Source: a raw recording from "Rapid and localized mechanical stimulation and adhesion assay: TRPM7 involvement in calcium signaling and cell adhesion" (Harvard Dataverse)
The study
The authors briefly vibrate the soft gel beside cultured human umbilical vein endothelial cells (HUVECs), record intracellular calcium, and test the effects of gel coating and of siRNA against the ion channel TRPM7.

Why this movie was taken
It is one of many single-field recordings, here a non-targeting siRNA control (electroporated 2 days earlier) for comparison with TRPM7 siRNA; it was not chosen for what it shows. Cells sit on fibronectin-coated 20 kPa polyacrylamide at 37 C. Left: DIC. Right: same field, YPet/ECFP ratio of the Cameleon sensor (higher = more calcium), log colours: blue <=1.5, cyan 2.0, green 2.7, yellow 3.7, red >=5. Brightness follows sensor fluorescence; colour in dim areas is unreliable, and YPet saturation lowers the ratio in the brightest pixels. No bleach or drift correction. Widefield 40x, about 0.4 µm per pixel (inferred). There are 26 unevenly spaced frames over 667 s: frames 1-6 every 30 s (0-150 s), a gap, frames 7-15 every 6-10 s (277-337 s), then every 30 s. The stimulus fell in the gap (150-277 s): a glass probe set about 6 µm from a cell edge, vibrated at about 207 Hz and lifted. The vibration is not filmed; the probe position and target cell are not logged.

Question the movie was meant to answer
Does the calcium ratio differ before and after the probe vibration, and if so where and for how long?

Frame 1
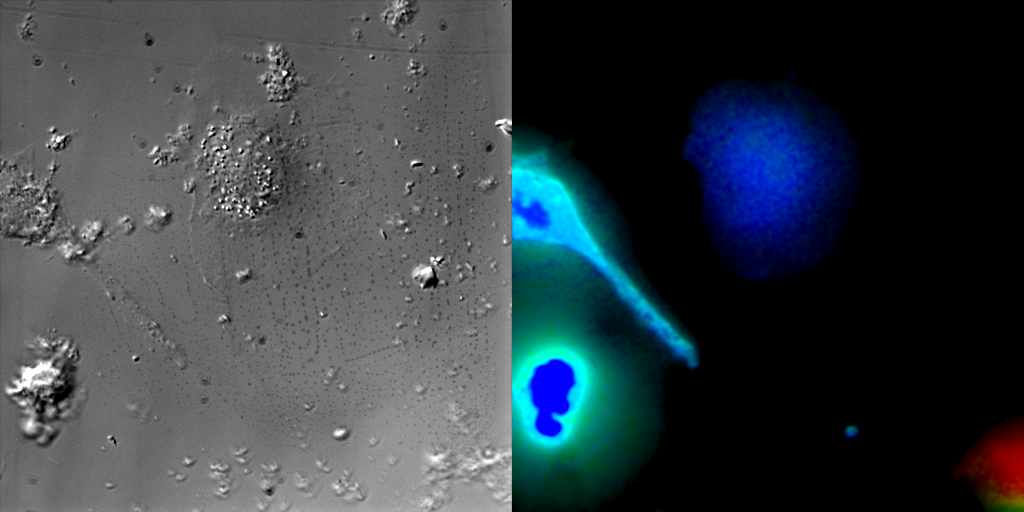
These are human endothelial cells gripping a soft, fibronectin-coated gel, normally through integrins that link the matrix to actin. They keep cytosolic calcium low by pumping it out and into the ER. Stretch can admit calcium through mechanosensitive channels, possibly including TRPM7, which the control siRNA should leave intact, and ER release can amplify it. Cameleon reports the rise because calcium folds it, increasing energy transfer from ECFP to YPet. The experiment will ask whether shaking the gel beside a cell, pulling on its adhesions, triggers such a signal.

Now, before stimulation, the cells differ. The elongated cell at the edge of the field extends a long, thin process and holds a fairly even ratio near 2 from body to tip, consistent with rest. The spread cell, with a granular centre and thin margin, expresses little sensor; its low ratio is a weak guide to its calcium. The rounded, blebby cell below is poorly spread and probably stressed or dying; its low-ratio core most likely reflects YPet saturation, as may the patch in the elongated cell's body, and its surrounding halo is largely out-of-focus light. A partly visible corner cell reads very high, perhaps from calcium overload, but its dim signal leaves that uncertain. One frame cannot establish a stable baseline.

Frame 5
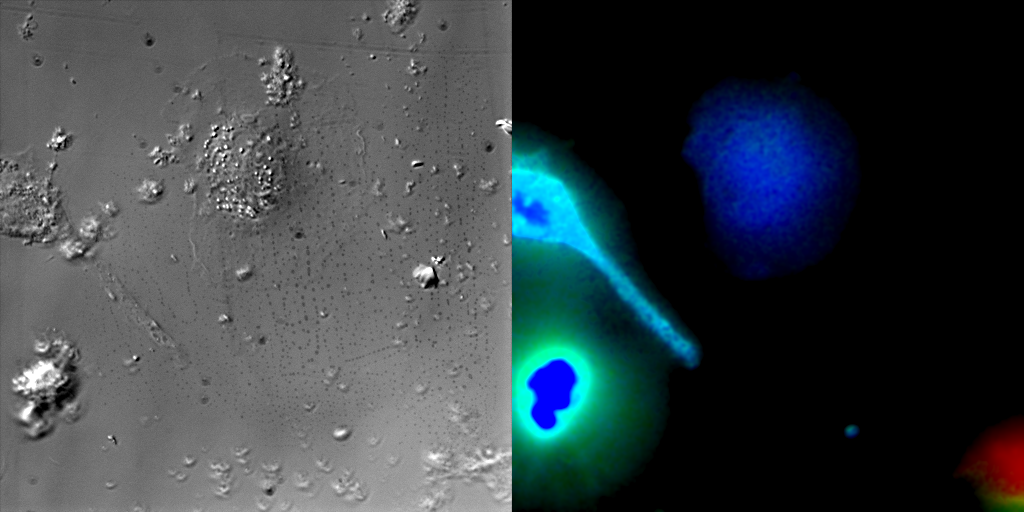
The cells are still in the pre-stimulus baseline (this fifth frame falls at about 120 s on the recording schedule), and the elongated cell shows no calcium transient. Its ratio stays near 2 from body to process across all five frames, so influx and release are probably balanced by pumping. Its process keeps its length while the tip becomes blunter, perhaps through small actin rearrangements at a stable adhesion.

The spread cell also keeps its low, dim ratio, but its thin margin shows clearer folds, suggesting actin-driven ruffling without a detectable calcium change; a slight focus shift could add to this.

The rounded cell is the least quiet: its lobes change shape from frame to frame, as expected when actomyosin pressure pushes out blebs and the cortex pulls them back. Its rim drifts slightly to a higher ratio, possibly a slow calcium rise, but neighbouring saturation, out-of-focus light and cell movement make that weak evidence. The corner cell stays very high, so its reading is sustained rather than a passing spike.

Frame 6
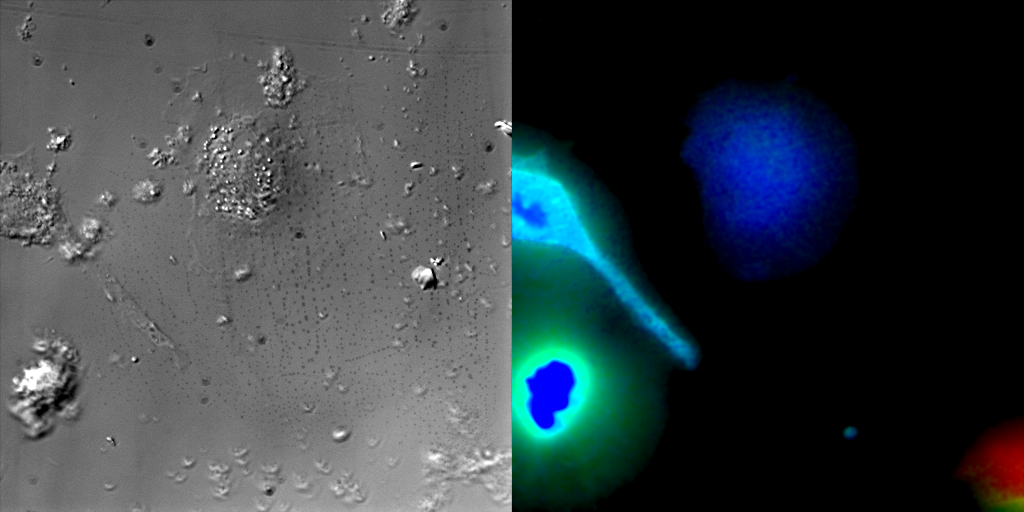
The endothelial cells reach the end of the baseline without a visible calcium transient; this sixth frame falls at about 150 s on the recording schedule, the last before the probe is used. The elongated cell still reads near 2 along its body and process, with the tip in place, so its calcium handling looks steady and its adhesions are probably holding. Sampling every 30 s could still miss a brief calcium spike.

The spread cell stays at the same low, dim ratio while its margin folds keep changing place and shape, fading along one side and reforming along the other. Its granules stay almost equally sharp, so a focus shift explains little of this, and actin-driven ruffling at resting calcium remains the better reading.

The rounded cell keeps remodelling its lobes, consistent with continued blebbing. Its rim edges up again, from about 2.05 at the start to nearly 2.2, but its changing outline keeps a slow calcium climb unproven. The corner cell remains very high. Any response should therefore be judged against each cell's own baseline.

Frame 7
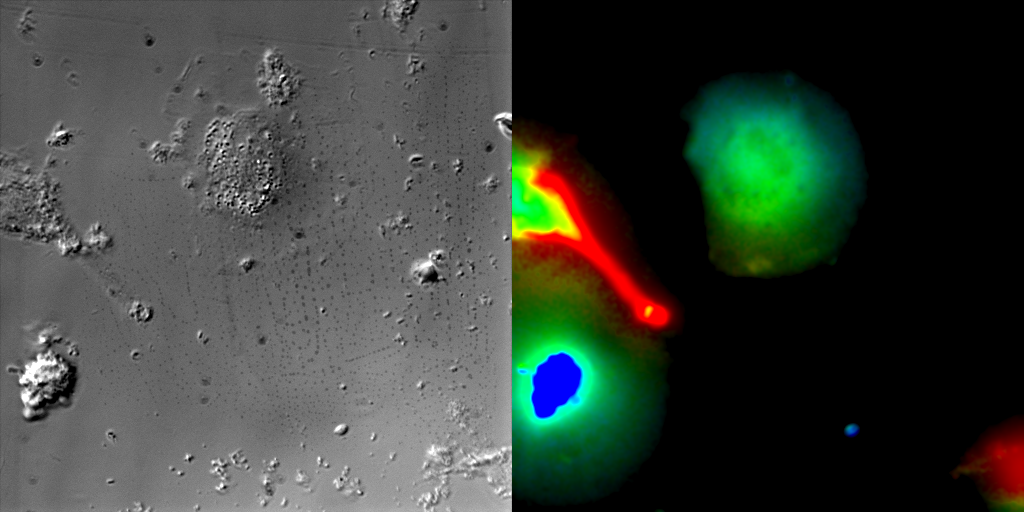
The elongated and spread endothelial cells have gone from quiet to strongly raised calcium across the unfilmed stimulation gap, and the rise is still crossing both; this seventh frame falls at about 277 s on the schedule. The elongated cell jumps from near 2 to 5 or more throughout its process, with the far corner of its body behind; lower patches inside its body and tip probably mark YPet saturation. The spread cell, from a resting 1.6, reads about 3 on its lower side but only 2.2 on its upper side. In earlier work with a similar vibrating probe, HUVEC calcium entered through stretch-activated channels and IP3-driven ER release spread it across the cell [PMC3203865]; membrane damage or ATP passing between cells could also contribute here.

The elongated cell's process has shortened by over a quarter, roughly 14 µm, and its tip has swollen into a knobbly bulb. Calcium-calmodulin can activate myosin light-chain kinase, so contraction pulling in a weakened adhesion is plausible; shaking could also have freed the tip directly.

The rounded cell has become more compact, and its rim reads only slightly higher, which its shape change or the neighbour's out-of-focus glow could explain. The corner cell was already very high. Onset was missed.

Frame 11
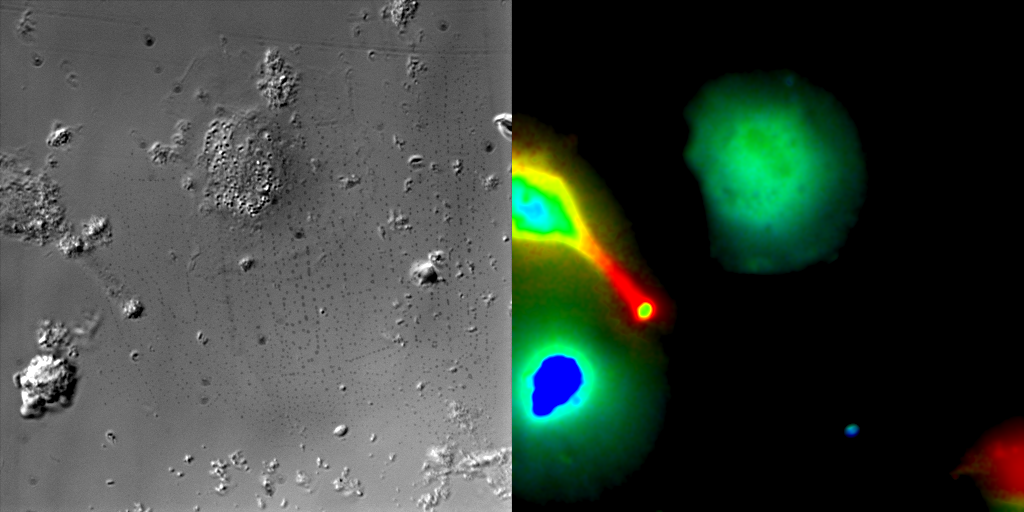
The two responding endothelial cells finish spreading their calcium signal and begin clearing it; this eleventh frame falls near 307 s. Within one frame of 277 s the lagging regions largely catch up: the far corner of the elongated body reaches 5 or more, and the spread cell's upper side climbs while its lower side already falls. The spread cell is nearly even and peaks at about 2.8 near 290 s. A front that moves on while its starting side declines fits ER release propagating through IP3 receptors, started by entry or ATP; the cells do not visibly touch.

Both then decline, the spread cell's ratio toward 2.4, the elongated body's rim from 5 or more to about 3.6, presumably as SERCA and membrane pumps outpace supply. The distal process stays at 5 or more, perhaps because entry or damage persists there; the colour ceiling could hide partial recovery.

The elongated cell's tip keeps retracting in view, by about 6 µm over 30 s, at roughly 0.4 µm/s at first and then slower. Calcium-driven contraction would do this, but so would elastic recoil of a process already torn free. The low core within its compacted bulb probably reflects saturation. The rounded and corner cells show no clear response.

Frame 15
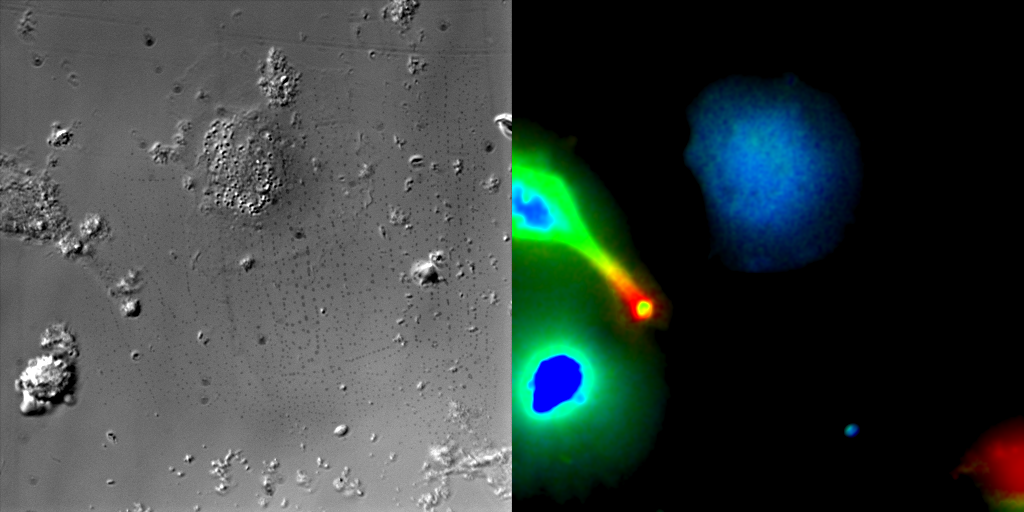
Both responding endothelial cells are now clearing calcium faster than it is supplied; this fifteenth frame falls near 337 s on the schedule. The spread cell falls across its whole width from about 2.4 to 1.75, close to its resting 1.6. Its upper side, the last to fill, is also slightly the last to clear at 330 s, and by 337 s the cell is even again, as expected if each region clears on a similar clock after its own rise.

The elongated cell recovers from the body outward: its rim drops from about 3.6 to 2.6, and the zone at 5 or more shrinks along the process toward the tip. SERCA and membrane pumps probably restore the body first, while continued entry or a small leak feeds the tip. Poorer local clearance could give the same gradient. The bulb's core ratio rises slightly, but saturation makes this uninformative.

The tip moves only about 1 µm, so retraction has nearly stalled; the new lump beside it looks like a fragment that drifted in, not a bleb. The rounded cell keeps remodelling its lobes, and the corner cell stays very high.

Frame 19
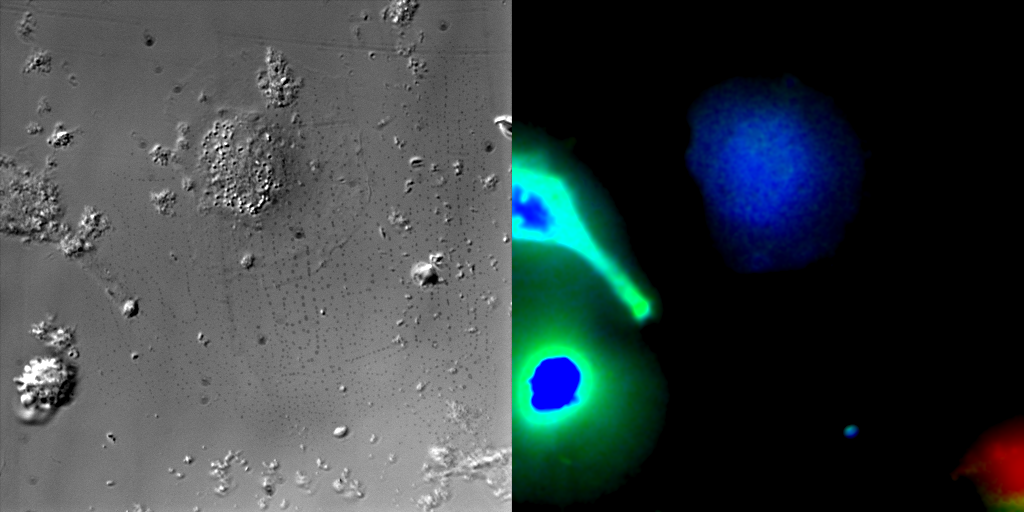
Both responding endothelial cells have nearly restored resting calcium; this nineteenth frame falls near 457 s on the schedule. The spread cell settles to its resting 1.6 within about a minute and stays there. The elongated cell's body returns more slowly, to about 2.2 by 397 s and 2.1 by 457 s, while its tip falls steeply from about 4.6 to 3 by 397 s, then slowly to 2.4. This slowing fits pumps removing less as calcium falls, with diffusion toward the recovered body probably helping.

The tip's recovery weakens my idea of lasting damage there: any leak probably resealed, or entry channels closed. Its low core merges with its surroundings as the ratio falls, supporting YPet saturation.

The process creeps back another micrometre or so and stays shortened, so lowering calcium has not prompted regrowth; rebuilding actin and adhesions would probably take longer. The nearby lump drifts away, confirming that it was a loose fragment. The rounded cell swells out a broad, smooth lobe from about 397 s, probably a large bleb, with a slight rim increase that its movement could explain; the corner cell remains high.

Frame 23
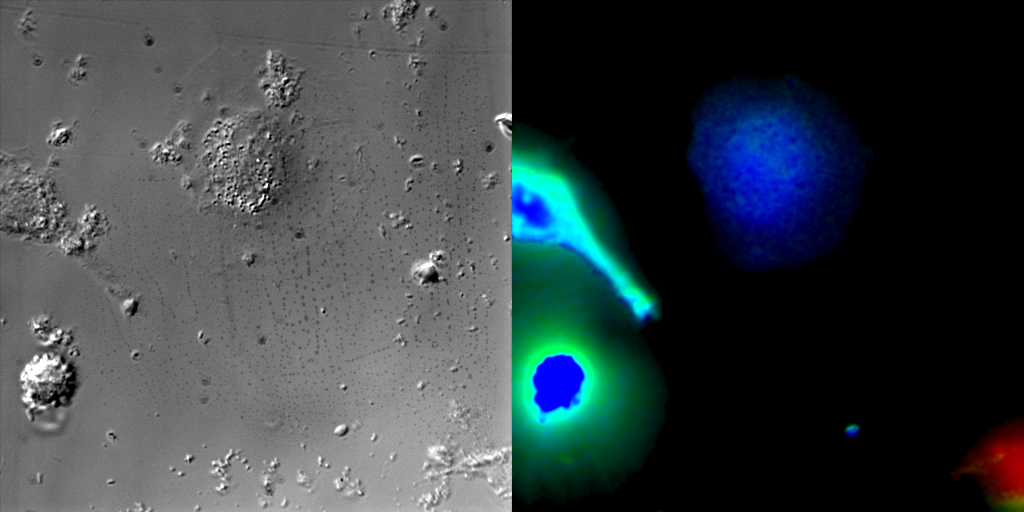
The elongated cell finishes most of the calcium clearance from its tip, so both responding endothelial cells are now near their resting levels; this twenty-third frame falls near 577 s on the schedule. The tip's ratio eases from about 2.4 to 2.2 by 487 s and then stays between 2.1 and 2.3, close to the body's 2.1, as pumps and leak probably come back into balance. The spread cell holds near 1.6, and neither cell shows a clear second rise. Isolated HUVECs given histamine mostly show one rise and a slow decay too, and only a small fraction oscillate [PMC4873241], so a single transient is not unusual, though 30 s sampling could miss short spikes.

The low ratio along one side of the process and body comes and goes, and probably reflects a small offset between the YPet and ECFP images rather than local calcium loss.

The process has not regained length, so its shortening outlasts the calcium signal, but faint thin prongs begin to show around its rounded tip from about 517 s, possibly new actin-based protrusions. The rounded cell keeps blebbing around its saturated core, and the corner cell remains very high.

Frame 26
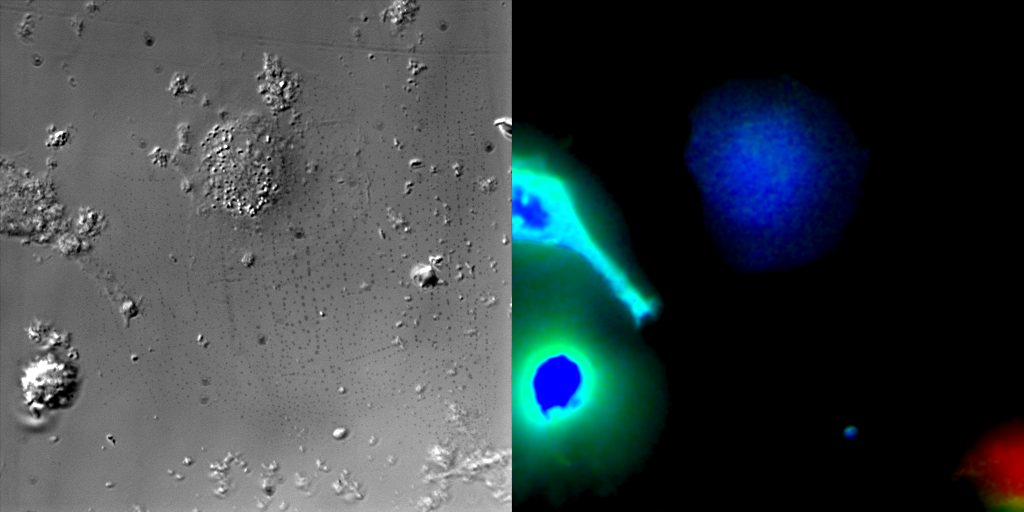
The elongated and spread endothelial cells hold near their resting calcium to the end of the recording (about 667 s on the schedule), so pumps and leak have probably rebalanced. The elongated cell's tip settles at about 2.1, matching its body, while the spread cell stays near 1.6.

So calcium did differ across the stimulus, for over a minute in the spread cell, two to three in the elongated body and four to five in its tip, counting from 277 s; the missed onset makes these minimum durations. This fits a brief trigger with slower local clearance, but one control cell field cannot separate TRPM7 entry from other channels, ATP or a resealed leak.

The retracted process has not regained length, but its rounded tip now puts out several thin prongs, about 3-4 µm long, with a faint veil of membrane between some of them. With the tip itself still, these are probably new actin-driven protrusions rather than fibres left by retraction, so the cell may be starting to probe the gel again once calcium is low. The rounded cell's core outline keeps changing and its rim ratio dips slightly, which further weakens the idea of a slow calcium rise. The corner cell remains very high.

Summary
Endothelial cells keep cytosolic calcium low by pumping it out or into the ER; stretch can open entry channels, and ER release can amplify the signal. From 0 to 150 s the elongated cell held a Cameleon ratio near 2 and the dim spread cell about 1.6, so both looked at rest. By 277 s, after the unfilmed stimulus, the elongated cell's process read 5 or more and was over a quarter shorter, and the spread cell read about 3 on one side and 2.2 on the other. Calcium was still crossing both cells: one frame later the lagging regions had largely filled, and the spread cell peaked near 290 s at about 2.8. Clearance, presumably by SERCA and membrane pumps, then dominated: the spread cell was back near baseline by about 367-397 s and the elongated body by about 457 s, while the tip fell from 5 or more to about 2.4 by 457 s and eased to about 2.1 by the end. The process retracted about 6 µm more between 277 and 307 s, ended over 40% shorter and did not regain length, but its tip put out small prongs late in the recording. The rounded cell kept blebbing and the corner cell stayed very high, neither with a clear response.

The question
Yes, the ratio differs, but the movie answers only partly. Frames 1-6 (0-150 s) show stable baselines in the two responding cells; frame 7 (277 s) shows both raised throughout most of their area; the spread cell peaks by frame 9, and the later frames show recovery. Counted from 277 s, elevation lasted over a minute in the spread cell, two to three in the elongated body and four to five in its tip. These are minimum durations because onset fell in the gap, and saturation and the colour ceiling hide the elongated cell's true peak. With no logged probe position and no unstimulated or TRPM7-depleted comparison here, the movie cannot prove that vibration was the cause or identify the channel. Another control recording of the dataset also shows a rise that starts on one side and fills the cell, as expected for a local stimulus, but a TRPM7-siRNA recording begins with a local high-calcium patch before its logged stimulus, so calcium can also rise without one.

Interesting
First, the elongated cell's tip recovers minutes after its body. Persistent entry, a resealing leak or poor local clearance could explain this. The lag is clear, its cause uncertain; a membrane-impermeant dye and calcium removal during recovery would help separate these.

Second, the process retracts, still moving at roughly 0.4 µm/s when filming resumes and slowing over the next half minute, and stays short after calcium returns to rest. Calcium-driven myosin contraction is plausible, but shaking or the probe could have detached the tip and let it recoil. I am sure of the shortening, not the cause; filming the gap with calcium chelation or myosin inhibition would test it. The prongs that appear once calcium is low are probably new protrusions, but a longer recording is needed to show regrowth.

Third, two cells without visible contact respond, and at 277 s the leading parts were the elongated cell's process and the spread cell's lower side, which was already falling one frame later as the upper side rose. Both could face a common source near the process tip, either gel strain or ATP from a stressed cell. The direction of travel in the spread cell is clear; the common source is a moderate-to-weak inference. In earlier work with a similar device, whole-cell HUVEC responses needed stretch-activated entry followed by IP3-driven ER release [PMC3203865]. Fast imaging with a logged probe position, plus apyrase or P2 receptor blockers, would distinguish strain from ATP.

